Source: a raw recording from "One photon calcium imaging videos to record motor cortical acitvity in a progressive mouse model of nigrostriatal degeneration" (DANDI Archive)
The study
The authors image primary motor cortex (M1) repeatedly, at several ages, in MitoPark mice, which gradually lose nigrostriatal dopamine neurons, and in controls during a reach-to-grasp task. They ask how cortical activity and skilled movement relate to declining striatal dopamine.

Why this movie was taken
It is one of many recordings in the collection, not chosen for what it shows and possibly uneventful. It shows control mouse ncb1828 at the 16-week age point, freely moving; reach times are not given. M1 neurons, listed as layer 5 corticospinal, express viral CaMKII-GCaMP6f (brighter as calcium rises) and are seen from the side through a prism lens with a head-mounted one-photon microscope. Left: fluorescence with out-of-focus glow; any blood vessels look dark. Right: same field, local dF/F minus its 25 px blur, which removes field-wide changes, zeroed at each pixel's 25th percentile; black -0.5%, white +5.8%. Active neurons appear as bright spots; vessel edges can also show with motion or width changes. Excerpt of a longer 20 Hz recording, 7 raw frames averaged per frame (about 0.35 s), 0 to 59.45 s; brief events are blurred. No motion or bleaching correction; scale not recorded; view may be rotated or mirrored.

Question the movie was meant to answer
Which M1 neurons are active in this control mouse during a reach-to-grasp session, when and where, as a comparison for MitoPark mice?

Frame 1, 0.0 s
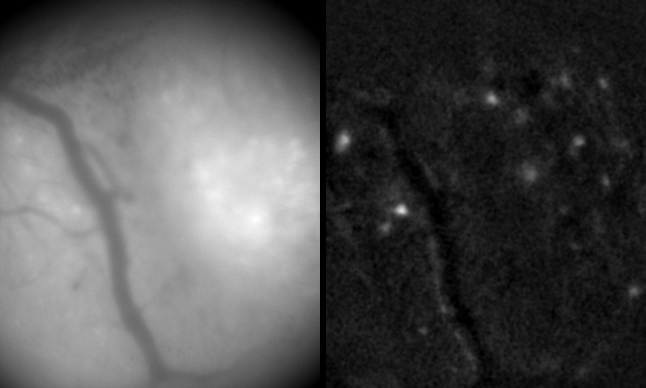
Motor cortex is at work here with sparse activity: roughly ten M1 neurons hold raised calcium while most of the field stays near its baseline. These GCaMP6f-expressing excitatory cells are listed as layer 5 corticospinal neurons, whose axons carry cortical output to the spinal cord. When such a neuron fires, voltage-gated channels admit calcium, GCaMP6f binds it and brightens within a fraction of a second, then fades more slowly as calcium is pumped out and the sensor releases it. Each spot therefore reports recent spiking, probably bursts, rather than single spikes.

A large vessel with side branches crosses the tissue, its haemoglobin absorbing light. The strongest cell lies close beside it with a weaker neighbour, another is active farther out on that side, and a looser scatter occupies the opposite side. There, the broad glow in the raw view probably reflects dense expression and out-of-focus neurons, so it does not itself mean more firing. The pale strip along the vessel wall is better explained by movement or width change than by neurons.

Nigrostriatal dopamine should be intact in this control, so its firing patterns offer a reference for MitoPark mice. Without reach times, I cannot tell whether these cells are driving a reach, posture or something else.

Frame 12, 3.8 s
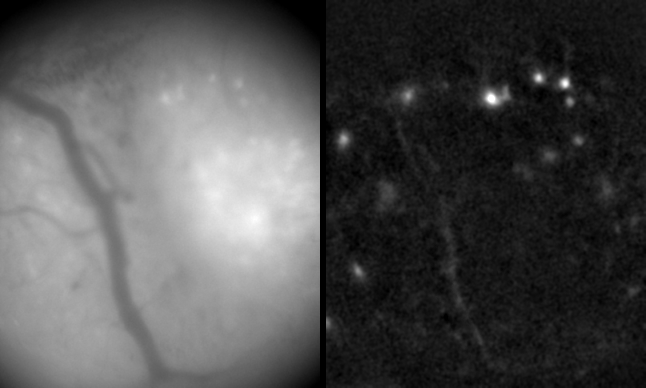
Activity is passing from one set of M1 neurons to another while the number of active cells stays small. The strong cell beside the vessel and its neighbour peak between 0.3 and 1.0 s, then fade together and are nearly at baseline by 3.1 s. In other work, GCaMP6f signals from brief firing in cortex decay within a fraction of a second, so this slower decline, which halves in about 1 s, probably reflects firing that tapers off or a large calcium load. A blurrier cell on the far side peaks around 1.0 s, then also declines.

Meanwhile a neuron active from the start climbs to the brightest in the field, which implies renewed or faster spiking. A close neighbour joins by 2.1 s and soon weakens, then several cells in the same band light up between 2.8 and 3.8 s, bright enough to show in the raw view. Shared input could recruit them together, but a link to reaching is untested.

The vessel's contrast reverses within about 0.3 s as the tissue moves sideways, favouring movement over dilation.

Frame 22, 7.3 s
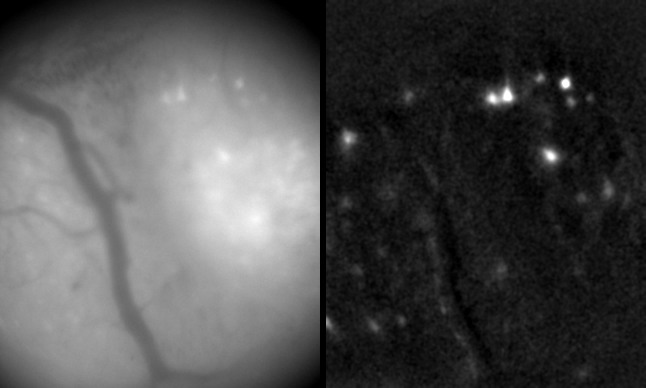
M1 activity continues as overlapping episodes in individual neurons rather than one shared burst. In the adjacent pair, the weaker partner recovers by 4.5 s, dips around 6.6 s, then overtakes its declining neighbour by 7.3 s. These opposite trends argue against simple light spill and suggest partly separate input or firing. The rising cell's tapered body, with a faint process pointing toward the upper tissue, fits a pyramidal neuron and its apical dendrite.

In the same band, one cell stays strongly active, another dims, and a third brightens by 4.5 to 4.9 s and largely fades by 6.6 s. A deeper-lying neuron, if that direction is toward white matter, gains calcium in steps until it stands out in the raw view, probably through repeated spiking. Across the vessel, a small cell peaks near 4.9 s and fades over the next two seconds.

The vessel gains pale and dark opposite edges, supporting a sideways tissue shift.

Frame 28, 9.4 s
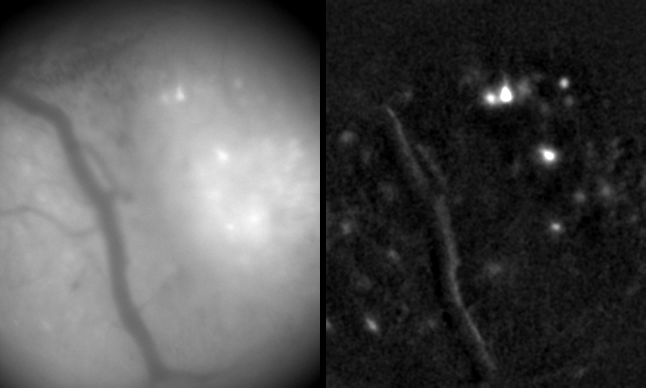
M1 keeps a few neurons active for seconds while others take briefer turns. The tapered pyramidal neuron brightens further from about 8.4 s and is the strongest cell by 9.1 s, with the process above it still visible, whereas its partner stays bright but weaker. The deeper-lying neuron also holds its calcium high; because GCaMP6f usually decays in under a second, both are probably still spiking repeatedly.

The bright neuron farther along the same band loses signal from 8.4 s. Beyond the deeper-lying cell, one small neuron peaks around 8.0 to 8.4 s and fades, while another rises from 8.0 s to 9.4 s. Across the vessel, one cell peaks near 8.0 to 8.4 s, and a bright outlying cell declines. The diffuse glow growing beside the tapered neuron could be an out-of-focus cell or active neuropil.

At 9.4 s the vessel's pale and dark edges swap sides as the bright cells shift slightly together, so the tissue moved, perhaps with the mouse.

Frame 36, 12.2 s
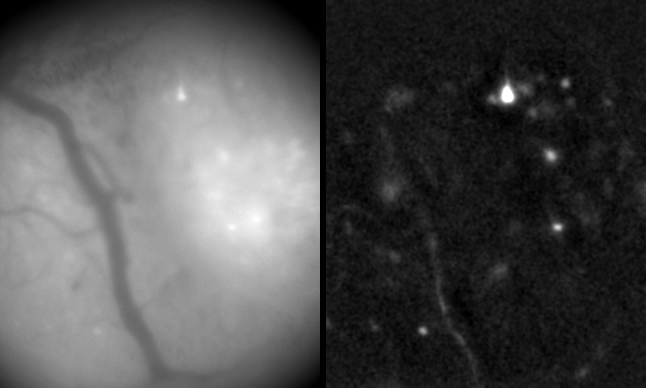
M1 output is narrowing onto a few persistently active neurons. The tapered pyramidal neuron keeps its calcium high throughout and stands out more in the raw view by 12.2 s, while its partner fades steadily from 9.8 s to a weak remnant. Its calcium is not flat: it peaks near 10.1 s, dips by 10.8 s and peaks higher near 11.5 s, which suggests repeated bouts of spiking on top of slow decay. The divergence from its partner again points to separate firing. The tapered cell's upward process remains visible and strengthens with the soma, consistent with calcium entering the apical dendrite, probably as spikes propagate back into it, although glow from the bright soma could contribute.

The deeper-lying neuron dims gradually over two seconds, slower than GCaMP6f decay after brief firing usually is, so its spiking is probably tapering off. The small neuron beyond it brightens until about 11.5 s and then eases slightly. Across the vessel, a new cell appears at 11.2 s, peaks at 11.5 s and is already fading by 12.2 s. A diffuse spot beside the vessel grows, perhaps an out-of-focus neuron.

The vessel edges fade by 10.5 s and briefly return at 11.2 s, but these calcium trends remain once the small tissue shift is allowed for.

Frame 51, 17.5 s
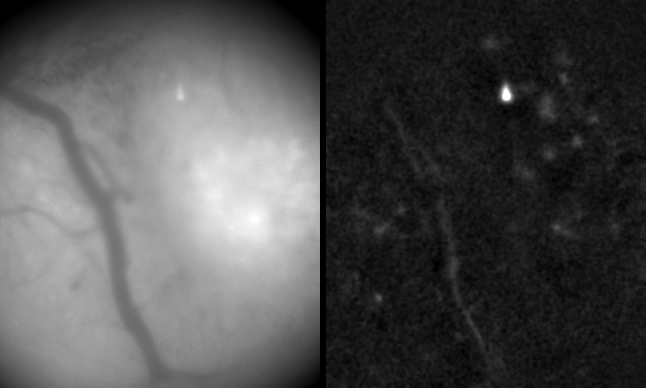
The tapered pyramidal neuron fires one more bout and then winds down while the set of active M1 neurons around it turns over. After dipping by 13.3 s, its calcium climbs to its highest level so far at 14.0 to 14.3 s, about 11% above baseline, probably from a new burst. It then falls steadily to about 6% by 17.5 s, still the highest in the field. The process above it fades too, so its spiking has probably slowed. The deeper-lying neuron and the small one beyond it decline over several seconds.

Others take over briefly. A blurred source beside the tapered neuron peaks around 14.0 to 14.7 s, and a second one just above it peaks at 16.1 to 16.4 s, so the glow probably comes from two out-of-focus cells. Across the vessel, the compact cell that led at the start and its elongated neighbour fire together again, rising from 15.4 s, peaking near 16.1 s and mostly fading by 17.5 s. Their joint return, with the vessel nearly still, points to shared input, or to a cell and its process, rather than movement. At 16.8 s several spots near the tapered neuron brighten, most only transiently.

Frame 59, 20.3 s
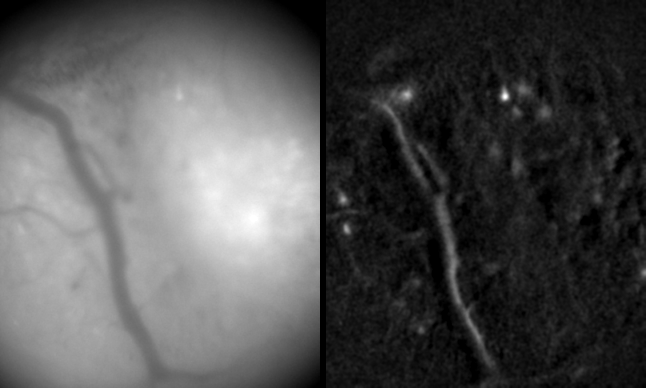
M1 activity is shifting away from the tapered pyramidal neuron toward cells around it and across the vessel. Its calcium falls steadily until only a small bright core remains by 20.3 s and it is faint in the raw view. This decline is slower than GCaMP6f usually decays after firing stops, so its spiking is probably winding down.

Beside it, a blurred source brightens until about 19.2 s and then weakens, while two closer neighbours emerge by 19.9 s. Their different timing suggests separate sources rather than glow from the fading cell. A cell beside the upper vessel builds from 18.9 s and stays active. On the far side of the vessel, one compact cell appears by 18.5 s and a neighbour strengthens after it, while a cell nearer the vessel lights up briefly and fades.

At 17.8 and 20.3 s the vessel edge brightens with a dark flank, indicating tissue movement; the mottling over the dense region at 20.3 s is probably not firing.

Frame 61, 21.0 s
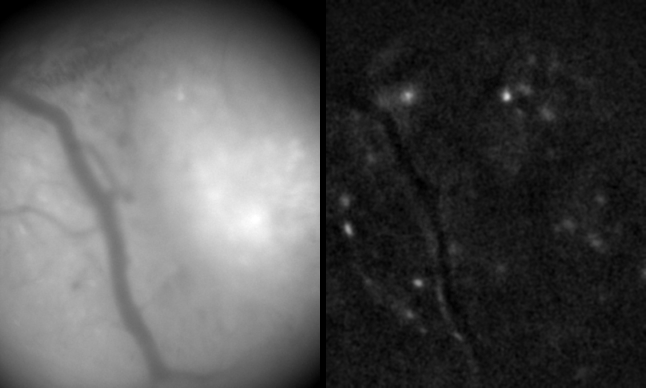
M1 adds a neuron across the vessel while the cells already active mostly hold their calcium. The new cell is barely visible at 20.3 s, stands out by 20.6 s and is brighter at 21.0 s. It rises while the vessel edge is still bright and stays after that edge goes dark, so this is probably new spiking rather than movement. A fainter cell nearby persists, but the thin streak beside it could be a process or a small vessel's edge.

The tapered pyramidal neuron keeps its small bright core, so its decline has slowed, probably with some spiking continuing. Its two neighbours, the cell beside the upper vessel and the compact pair across the vessel also remain active.

By 21.0 s the tissue has shifted, moving the bright cells slightly together. The mottling over the dense region disappears with this shift, supporting its reading as motion, and two blurred spots below the tapered neuron fade too. Three faint spots now seen in the dense region may be weakly active cells that the mottling had hidden.

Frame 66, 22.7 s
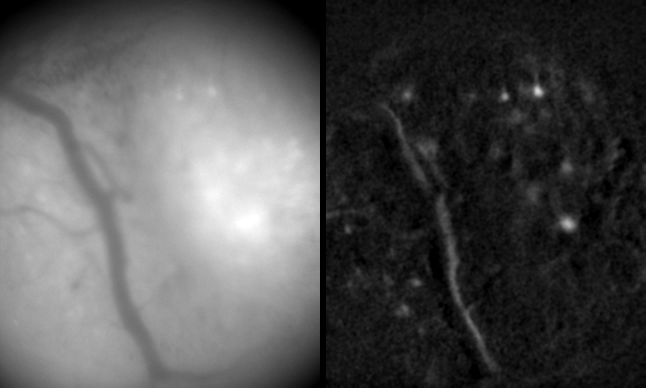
M1 activity moves to two new leading neurons while the cells across the vessel quiet down. A neuron in the same band as the fading tapered pyramidal cell stands out by 22.4 s and is the brightest by 22.7 s, clear in the raw view too. A thin process extends from it toward the upper tissue, so it is probably another pyramidal neuron with calcium in its apical dendrite.

In the dense region, one of the three faint spots brightens sharply between 22.0 and 22.4 s while the vessel changes little, which supports reading that spot as a neuron that has started firing strongly. The spot above it appears with the motion mottling at 22.7 s but stays once the tissue shift is allowed for, so it is probably a neuron too.

Across the vessel, the compact pair and the most recent cell decline; a lower neighbour peaks around 22.0 to 22.4 s, then weakens. The vessel edge flares at 21.7 and 22.7 s, nearly vanishing between, consistent with repeated tissue shifts.

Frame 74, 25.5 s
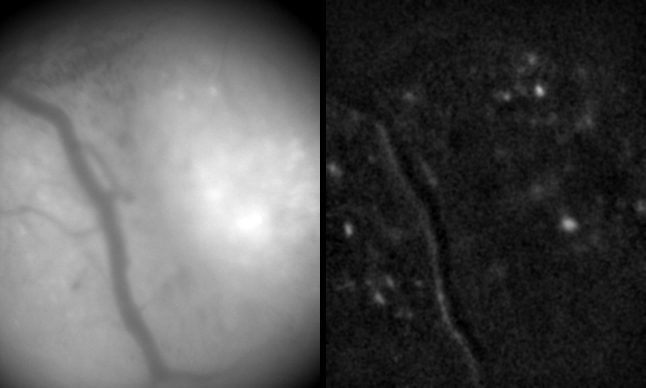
M1 neurons on both sides of the vessel become active within about a second of each other. Across the vessel, two cells brighten by 23.1 s. By 23.8 s, four compact cells stand in a row with a stronger neuron above them. The group stays bright through 24.1 s as the vessel edge and motion mottling weaken, which supports firing over tissue movement. Shared input could recruit these neighbours together, though no reach is marked. Most have dimmed by 25.2 s, when a cell just below the row becomes visible.

In the opposite band, the pyramidal neuron peaks around 23.8 s, as a close neighbour and a cell above it join, then these cells weaken at different rates. The strong neuron in the dense region stays bright throughout, probably spiking repeatedly and independently of the brief group. The spot above it peaks by 23.1 s and fades over about a second; this smooth decline remains when the tissue shift is allowed for, so it fits a brief burst in a neuron. The vessel's dark and pale edges swap by 25.2 s, marking another tissue shift.

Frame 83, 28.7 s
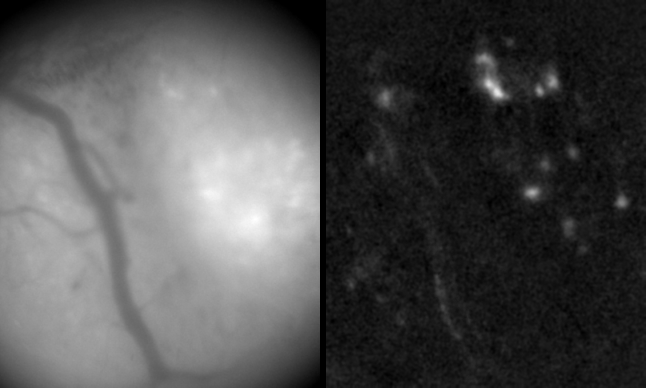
M1 activity shifts from the cells across the vessel into a strongly active cluster in the upper band. Across the vessel, a cell below the earlier row and another nearer the upper tissue peak around 26.2 to 26.6 s, then mostly fade by 28.0 s. The row itself stays quiet, so these are different neurons rather than a repeat of the earlier group. The compact upper-band cell peaks at about the same time and weakens. Nearby, a faint glow builds from 27.3 s into a curved chain of bright spots, clear in the raw view by 28.7 s. It keeps growing as the vessel edges vanish at 28.0 s, which supports firing over movement. The chain probably contains several neighbouring neurons, perhaps sharing input, although a process could link some spots. A cell beside the compact one also joins, as does one beside the upper vessel.

In the dense region, the long-active neuron dims from 27.3 s as a separate cell, away from the earlier spot above it, rises and stays bright. Two outlying cells light up with it; one then weakens and the other eases only slightly.

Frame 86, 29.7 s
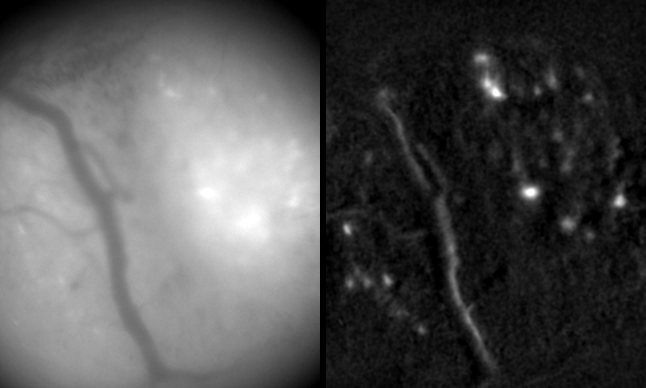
The row of M1 neurons across the vessel fires together again while the upper-band cluster continues. Three of its four cells and the stronger neuron above them are faint at 29.0 s and stand out as compact spots by 29.4 s. Most are still gaining calcium at 29.7 s, while the fourth row cell stays silent. The tissue is shifting at the same time, but the spots remain when that shift is allowed for, which favours firing over motion. Much the same group was active near 23.8 s, so shared input may recruit these neighbours repeatedly, perhaps around movement; without reach times, this stays a guess.

In the dense region, the leading neuron has jumped by 29.0 s and holds that level, probably through renewed spiking. A faint streak rising from it could be its apical dendrite, but it strengthens with the motion mottling. The outlying cell brightens.

The chain's upper bend levels off while its lower spots rise slightly, leaving separate peaks that support several neurons rather than one process. The compact pair beside it and the cell at the upper vessel decline.

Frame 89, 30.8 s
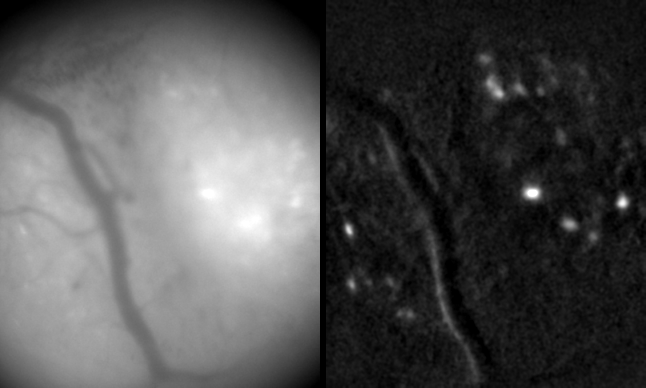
M1 keeps its strongest neurons in the dense region active while firing in the upper-band cluster changes hands. The leading neuron holds its high calcium throughout, and the outlying cell stays bright after the mottling above it disappears by 30.4 s, so both are probably still spiking repeatedly. A rounder neighbour beyond the leader strengthens until 30.4 s, then eases slightly. The streak above the leader outlasts the mottling at 30.4 s, which favours an apical dendrite, but it vanishes as the tissue shifts at 30.8 s, so motion may still contribute.

The chain's lower cells dim over about a second while a neuron just beside them rises by 30.4 s, more evidence of separately active neighbours.

Across the vessel, the row fades gradually and the lowest cell is nearly gone by 30.4 s, yet a close pair between them emerges and the uppermost bright cell stays active. The recruited group is therefore dispersing unevenly, as expected if each neuron has its own firing and input.

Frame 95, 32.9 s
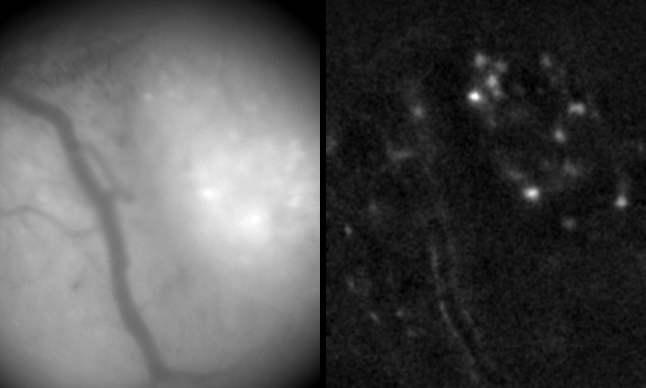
M1 activity re-forms in the upper band with different neurons in the lead. The lower chain cell fades while the cell above it peaks around 31.5 to 31.8 s, joined by a close neighbour. A neuron on the vessel side then climbs from barely visible at 31.5 s to the cluster's brightest by 32.5 s, clear in the raw view. It stays bright as the vessel edges weaken at 32.9 s, favouring firing over movement. The compact cells on the other side fade by 31.8 s, while one farther along rises from 32.2 s. This staggered order suggests neighbours recruited in sequence rather than one shared burst.

In the dense region, the leader dims slowly, probably as its spiking tapers, and its rounder neighbour fades faster. A diffuse oblique streak grows beside the leader through 32.5 s, perhaps a dendrite or out-of-focus cell.

Across the vessel, the recruited group continues to quiet.

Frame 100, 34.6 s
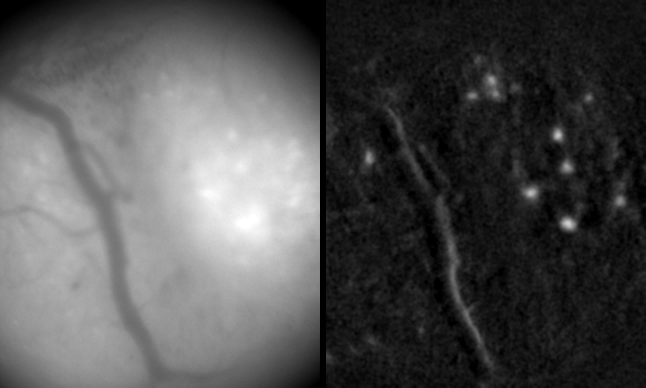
M1 activity passes from the upper-band cluster to a staggered set of neurons in the dense region. A cell between the cluster and the long-active leader brightens sharply through 33.6 s, and a tapered neighbour below it sharpens from a faint glow over the same time; both stand out in the raw view before easing. A rounder cell, probably the one that faded last time, rises only from 33.9 s and is the brightest by 34.6 s, suggesting renewed spiking. It climbs between 33.9 and 34.3 s while the vessel edge stays weak, which favours firing over motion.

The leader keeps dimming slowly, and the oblique streak beside it largely fades by 33.9 s. In the cluster, the vessel-side cell weakens from 33.2 s while its neighbour peaks near 33.9 s, so their firing remains separate.

Across the vessel, one cell stands out by 34.3 s and persists as the lower spots fade. The dark-flanked vessel edge at 34.6 s marks another tissue shift.

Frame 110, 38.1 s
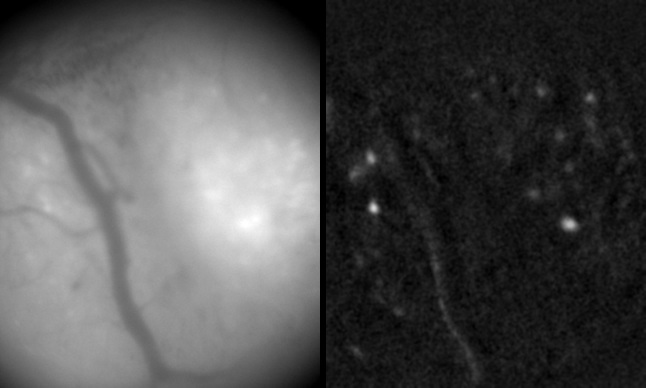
M1 activity drains from the upper band and most of the dense region while a small group across the vessel takes over. The upper-band cluster dims from 35.3 s and is nearly silent by 37.4 s, and the sharp cell and its tapered neighbour in the dense region fade over about two seconds. The long-active leader keeps dimming to a faint spot by 38.1 s. These staggered declines fit neurons whose spiking tapers off separately.

The rounder cell dims until about 37.1 s, then rebounds by 37.4 s and is the strongest in its region at 38.1 s, probably with a fresh burst.

Across the vessel, a neighbour joins the persistent cell by 35.3 s, peaks near 36.4 s and weakens. A third cell just below emerges at 35.7 s, wavers around 37.4 s, then becomes the brightest there by 38.1 s and shows in the raw view. It strengthens as the vessel edge nearly disappears, favouring spiking over motion. This group is smaller than the earlier row, so it need not reflect the same shared input.

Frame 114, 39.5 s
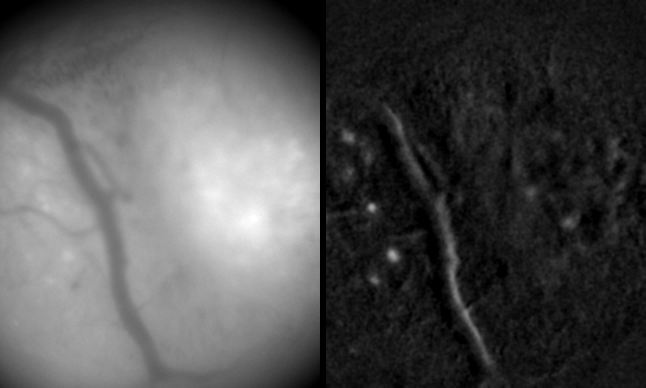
M1 activity across the vessel moves to a new pair of neurons while the dense region quiets. Both are absent at 38.5 s, appear together by 38.8 s and brighten by 39.2 s, when the vessel edges are weak, so this is most likely spiking rather than movement. The larger one stays bright at 39.5 s and is visible in the raw view, while its partner dims slightly. Their shared onset would fit common input, but their differing decline suggests separate firing. The compact cell above them, dominant at 38.1 s, dims slowly, and its two older neighbours fade by 39.2 s.

In the dense region, the rounder cell loses calcium steadily, so its rebound was brief. A small neuron nearby peaks around 39.2 s, and the last upper-band cells fade.

The vessel's dark flank swaps sides between 38.5 and 39.5 s, marking opposite tissue shifts. An outlying cell across the vessel, faint at 39.2 s, stands out during the second shift, so its rise is less certain.

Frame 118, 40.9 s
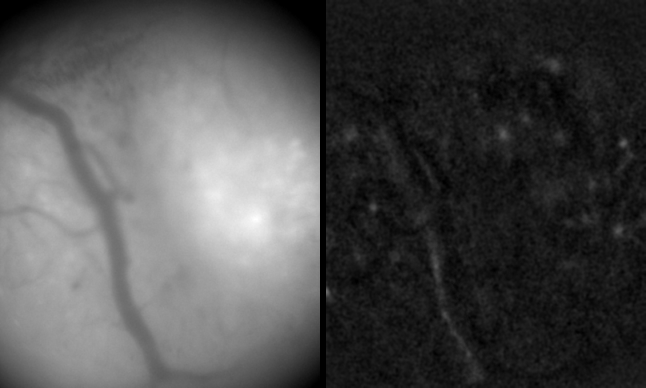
M1 replaces the pair across the vessel with a dispersed set of weaker neurons in the upper band and dense region. The larger cell of that pair loses much of its signal by 40.2 s and is nearly at baseline by 40.9 s, while its partner fades sooner. Both signals halve in about 0.6 s, among the quickest declines here, whereas many other cells take a second or more, so these two probably fired short bursts and stopped. The compact cell above them fades more slowly and is still visible, perhaps with some spiking left.

The rounder dense-region cell sinks into the background as a neuron farther out brightens from 39.9 s and persists. By 40.2 s one upper-band cell and another nearer the upper tissue stand out while the vessel edge is steady or weakening, which favours firing over motion; the latter dims by 40.9 s. The vessel contrast then drops sharply with another tissue shift, so the small spot and curved streak sharpening at the outer margin remain uncertain.

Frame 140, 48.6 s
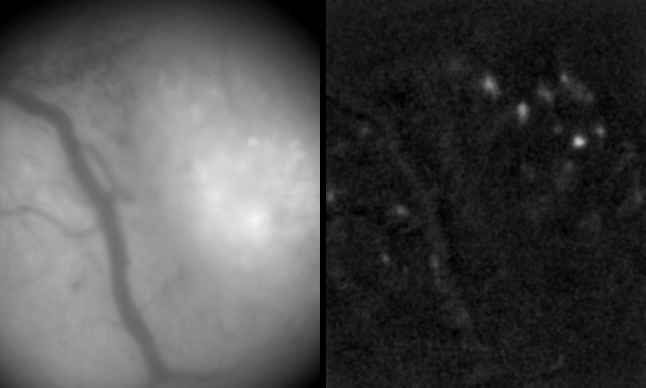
M1 activity moves from one strong neuron across the vessel, through a quiet spell, to a new upper-band group. The neuron across the vessel is the larger cell of the pair that fired near 39.5 s; nearly silent at 40.9 s, it is the brightest by 42.3 s, clear in the raw view while the vessel edge is weak. It dims by 43.4 s and is near baseline by 44.8 s, probably after a second, stronger burst, this time with little from its partner.

Several upper-band cells brighten between 42.7 and 43.8 s, some while the vessel edge is still weak, so they are probably firing. An elongated source there brightens by 44.8 s, perhaps two adjacent cells, as a diffuse one appears in the dense region. By 46.2 s no cell stands out, the quietest moment so far.

One upper-band neuron is visible by 47.2 s and peaks near 47.9 s, when the cell beside the vessel that led at the start also flares briefly. By 48.6 s both are dimming as a second upper-band neuron joins and a compact cell nearer the dense region becomes the strongest. The vessel edges fade meanwhile, favouring renewed firing over movement. Shared input could recruit this group, though their onsets are staggered.

The uncertain streak at the outer margin vanished by 42.3 s, so it was probably motion.

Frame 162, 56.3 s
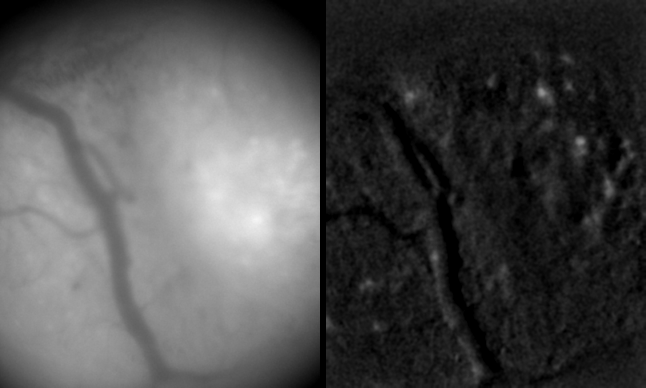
M1 keeps the upper-band group active but changes its leader every second or two. The compact cell nearest the dense region peaks at 49.3 s, still leads at 50.0 s and loses most of its signal by 52.5 s. It is the brightest again at 53.9 s, when it is visible in the raw view, so it probably fired a second burst. Between its two peaks, a neighbour on the outer side brightens at 50.7 to 51.1 s, and the cell nearest the vessel, which joined around 48.3 to 48.6 s, peaks again at 51.8 s and leads through 52.5 s. At 53.9 s several other neighbours are active too. The vessel edges are weak at 52.5 and 53.9 s, so the recovery is most likely spiking. Shared input could re-engage the group, with each neuron's own firing setting the order.

Across the vessel, only brief spots appear, the clearest near 50.4 s.

By 56.3 s the group has dimmed, though one member stands out. The main vessel and its branches turn dark as the tissue jumps sideways between 55.6 and 56.0 s, its largest shift so far. The main vessel also looks about 5% wider, but so abrupt a change fits displacement better than dilation alone. The spot beside the upper vessel begins brightening before the jump, so it is probably a neuron, at the place of the cell active near 20 s; most streaks in the dense region remain uncertain.

